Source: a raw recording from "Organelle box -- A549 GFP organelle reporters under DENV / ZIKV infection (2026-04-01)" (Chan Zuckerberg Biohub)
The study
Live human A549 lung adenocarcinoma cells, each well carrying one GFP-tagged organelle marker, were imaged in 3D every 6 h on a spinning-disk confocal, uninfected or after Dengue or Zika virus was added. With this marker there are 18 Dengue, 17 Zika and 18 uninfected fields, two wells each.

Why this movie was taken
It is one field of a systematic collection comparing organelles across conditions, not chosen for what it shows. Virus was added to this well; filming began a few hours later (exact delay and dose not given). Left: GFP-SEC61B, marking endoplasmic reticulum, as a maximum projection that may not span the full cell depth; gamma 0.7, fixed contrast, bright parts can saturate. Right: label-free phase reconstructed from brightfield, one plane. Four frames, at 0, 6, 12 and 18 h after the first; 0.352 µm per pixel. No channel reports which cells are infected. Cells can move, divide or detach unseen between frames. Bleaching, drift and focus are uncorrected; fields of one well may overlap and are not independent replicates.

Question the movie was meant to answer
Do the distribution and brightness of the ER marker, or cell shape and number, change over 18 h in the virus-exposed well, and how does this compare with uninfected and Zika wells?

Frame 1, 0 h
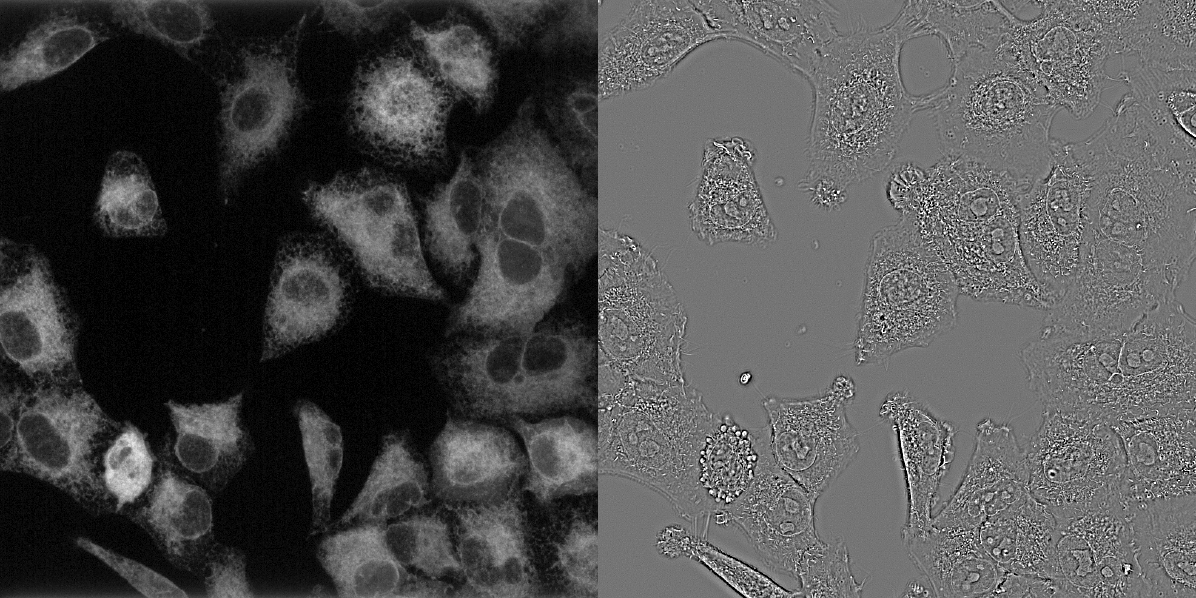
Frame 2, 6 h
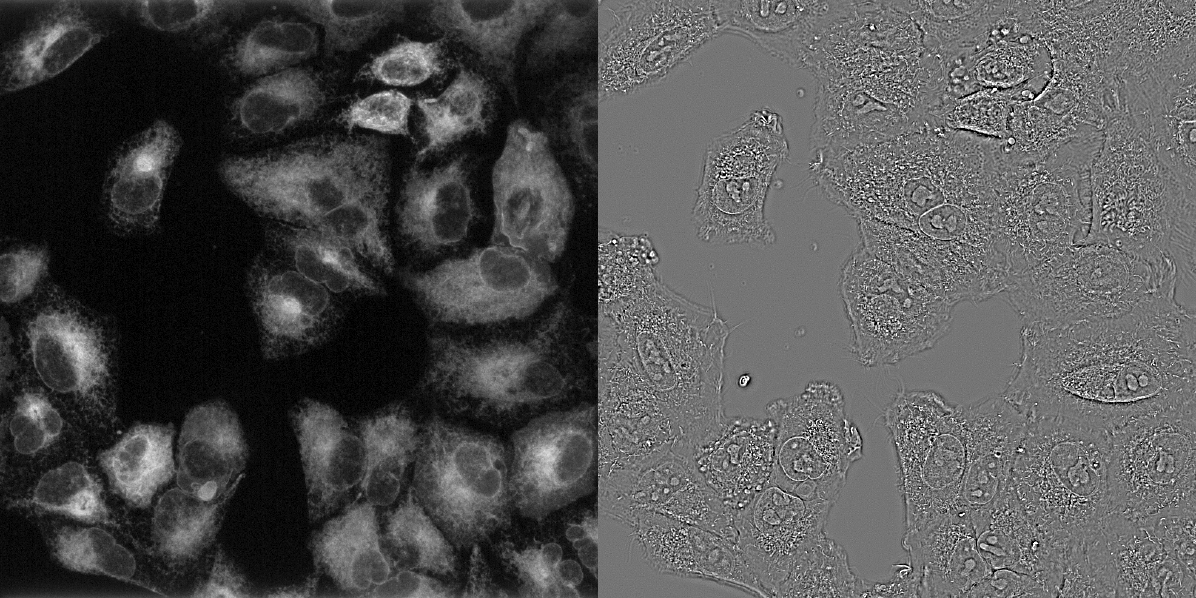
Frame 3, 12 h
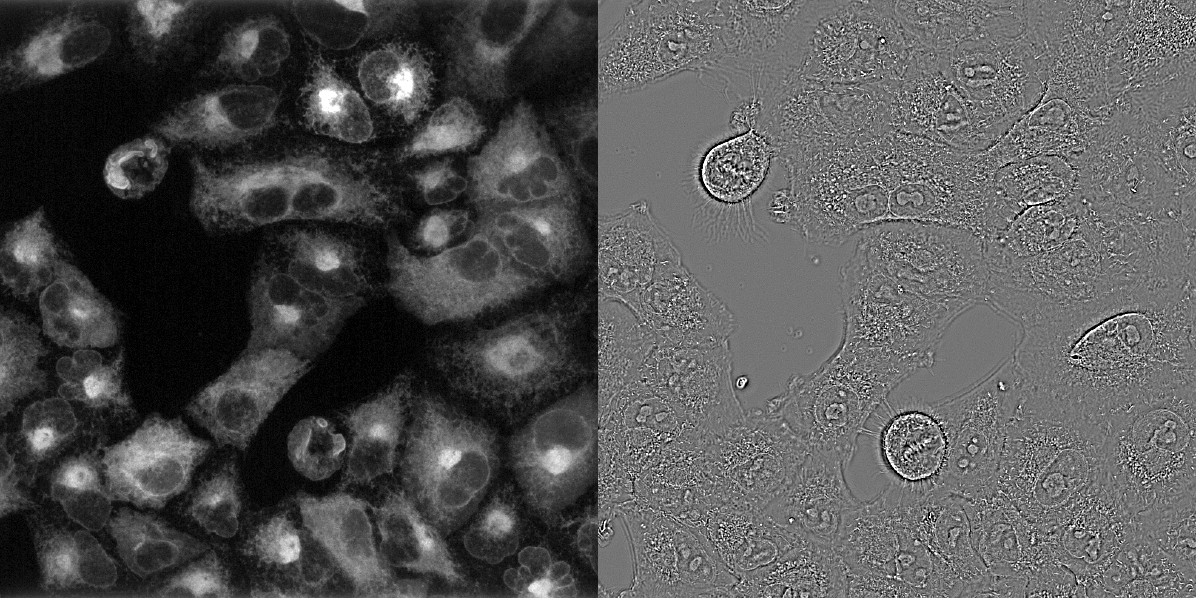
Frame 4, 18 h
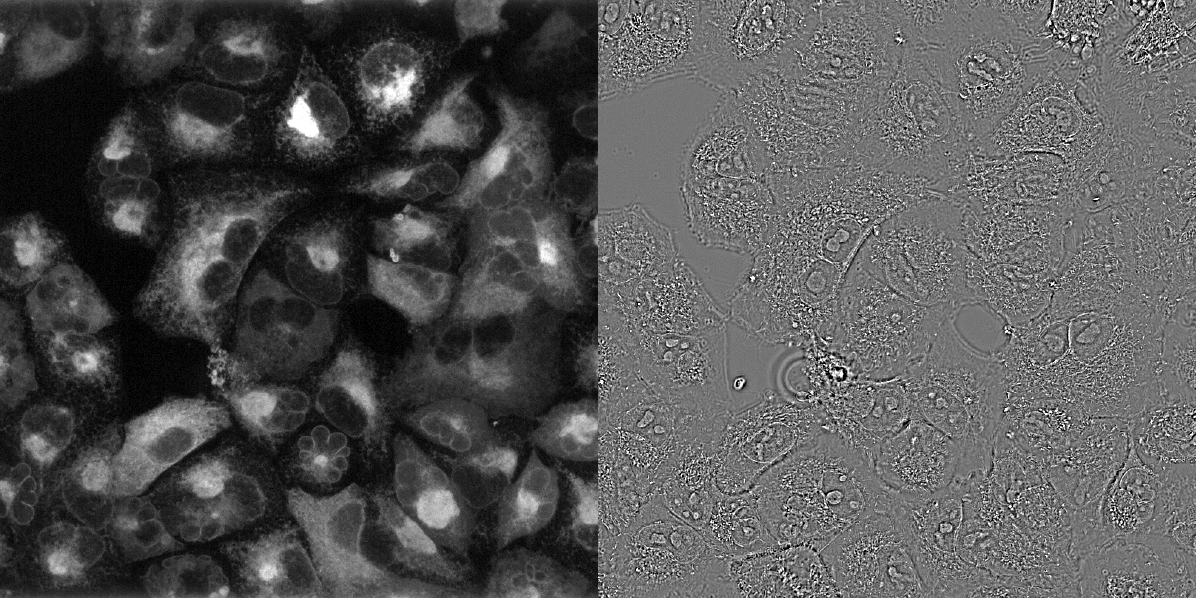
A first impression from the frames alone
ER gathers beside the nucleus in many cells within 6-12 h while the periphery thins and the nuclear-envelope rim stays. The frames show SEC61B spread in a lacy network at 0 h, discrete one-sided patches in some cells at 6 h, and patches in many cells at 12 and 18 h. Patch-bearing cells keep a crisp nuclear rim and sparse peripheral tubules. Earlier measurements gave a nearly constant mean with a falling median, which fits redistribution better than new marker synthesis. The sampled uninfected fields had almost no such spots. Other work links dengue and Zika to compact juxtanuclear ER. The unusual points are the fast onset in A549 and the apparent sparing of the nuclear envelope, as if peripheral ER were selectively gathered. Infection of individual cells is inferred, not shown.

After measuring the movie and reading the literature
Dengue-exposed lung cells gather ER beside the nucleus
In one filmed field from each of two dengue-exposed wells, roughly 60-70% of cells ended with their internal membrane network (the ER) gathered into a dense clump beside the nucleus, against few or none of the cells in two untreated wells; this resembles flavivirus replication compartments already described by others.

Three tests this claim needs cannot be run here: viral antigen per cell, an inactivated-virus control, and z-stacks. One that could be run, nuclear-rim sparing, came out against it: rims dimmed from 0.163 to 0.119 in the main field and 0.138 to 0.081 in the other Dengue well, with the ratio to nearby thin cytoplasm about unchanged, and rims dimmed in controls too (imperfect tracing).

What is seen is clear. At the start, the ER marker forms a broad network in each cell. By 18 h about 27 of 45 cells in this field carry a dense, smooth mass beside the nucleus, often in a nuclear indentation. The other Dengue well shows about 38 of 56 cells. Two Zika fields show about 12 of 60 and 6 of 48, some in vesiculated cells. Uninfected A1 shows none among about 45 readable cells; uninfected A2 shows 1 clear case, up to 4 if reticular ones count, of about 42. These are approximate, unblinded counts in six wells, one field each.

An automatic detector agrees in direction: patches hold 3.5% of cell signal at 0 h and 13.8, 21.4 and 22.1% later, and 1.0 to 26% in the second Dengue well, against at most 2.8 and 6.7% uninfected and 10.1% Zika. It is less specific: per area, Dengue exceeds A2 only 1.8-fold at 18 h, and looser settings blur the conditions.

Focus and clipping do not explain the patches. Maximum projection could exaggerate them where cytoplasm is thick, but all wells were projected alike. Crowding is a poor cause, since Zika fields are at least as full. Peripheral thinning is modest and partly shared with controls. Redistribution rather than local synthesis is inferred only.

The best explanation is the known flavivirus main replication compartment. PMC10754076 (opened) showed live that Zika gathers about half the ER beside the nucleus, with dsRNA and viral proteins, and states that Dengue does likewise. PMC7708840 found a dense central ER in Zika-infected cells with the same marker. PMC9640912 saw Dengue protease activity from about 8 h, so the onset is not unusually fast. The record has no paper.

What remains new is small: another cell line and marker, and a Dengue-over-Zika ranking that dose, timing or infected fraction could produce. That patch cells are infected, and that patches are replication compartments, is inference.

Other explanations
1. Crowding or time in culture: about 5% as main cause. For: A2 rises from 9 to 19 detected patches. Against: Zika fields fill at least as much (cell area 0.97 and 0.92 v 0.83 main) with far fewer dense patches; A1 reaches 0.92 with none clear.
2. Thicker cytoplasm in a maximum projection: about 5% as main cause, probable contributor. Lobed nuclei without dense patches occur in Zika and uninfected cells. Against: smooth, sharply bounded patches, about 10x the thin side, under the same projection in all wells. Z-stacks needed.
3. ER stress or reporter aggregation without replication: about 5%. For: vesiculated and rounded cells in Zika fields carry other bright SEC61B bodies. Not excluded without inactivated virus.
4. Focus, display or saturation: <2%.
Separate from cause: selective nuclear-envelope sparing, about 8%; the rim dims about in proportion to nearby cytoplasm. Less ER overlying the rim is a simpler reason for its crisp look (inference).

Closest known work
NEAREST: PMC10754076 (opened; parts read, supplement not seen). SAME: live imaging of an ER reporter shows flavivirus concentrating ER in perinuclear main replication compartments with dsRNA and NS proteins; 50.9% of cell ER in them against 26.7% in matched control regions; >80% of Zika-infected cells at 32 h; text says Dengue does the same (Figure S2B-E). DIFFERS: mostly Zika in HeLa with RR-mNeonGreen, rising from about 16 h after infection. LEFT AS NEW: only A549, SEC61B and a Dengue-over-Zika ranking with unknown doses.
PMC7708840 (opened): SAME: Zika in SEC61beta-GFP cells gives a dense crescent of central ER overlapping dsRNA. DIFFERS: U87, fixed at 48 h, no Dengue.
PMC9640912 (opened): SAME: Dengue live imaging; ER signal, including perinuclear, rises over 20-24 h, reporter cleavage from about 8 h after infection, so the onset here is not unusually fast. DIFFERS: lumenal reporter, read as ER expansion rather than gathering.
PMC10766649 (not opened; abstract opening only): flavivirus replication organelles need the nuclear-membrane protein SUN2; a lead only.

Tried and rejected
Automatic nucleus segmentation for the rim missed or mis-outlined many nuclei; replaced by hand-seeded tracing, itself imperfect. Its rim/outside ratio fell in the main field (2.49 to 1.77), also against sparing. The widest local window (sigma 35 px) separated conditions poorly (33 patches in A2, 53 in Zika A5 v 43 main at 18 h). At >2.2x threshold Zika A5 gave more patches (67) than the main field (57) at 18 h, though less area (7.6 v 9.7%). Top-5% signal share in A2 (0.170-0.173, flat) started above the main field's (0.149 to 0.196), so inequality of brightness alone does not mark Dengue. Phase texture differs between wells and rises with crowding, so phase was not used. A sixth movie could not be opened. Not done: cell tracking, blinded counting, a test of lobed-nucleus frequency.

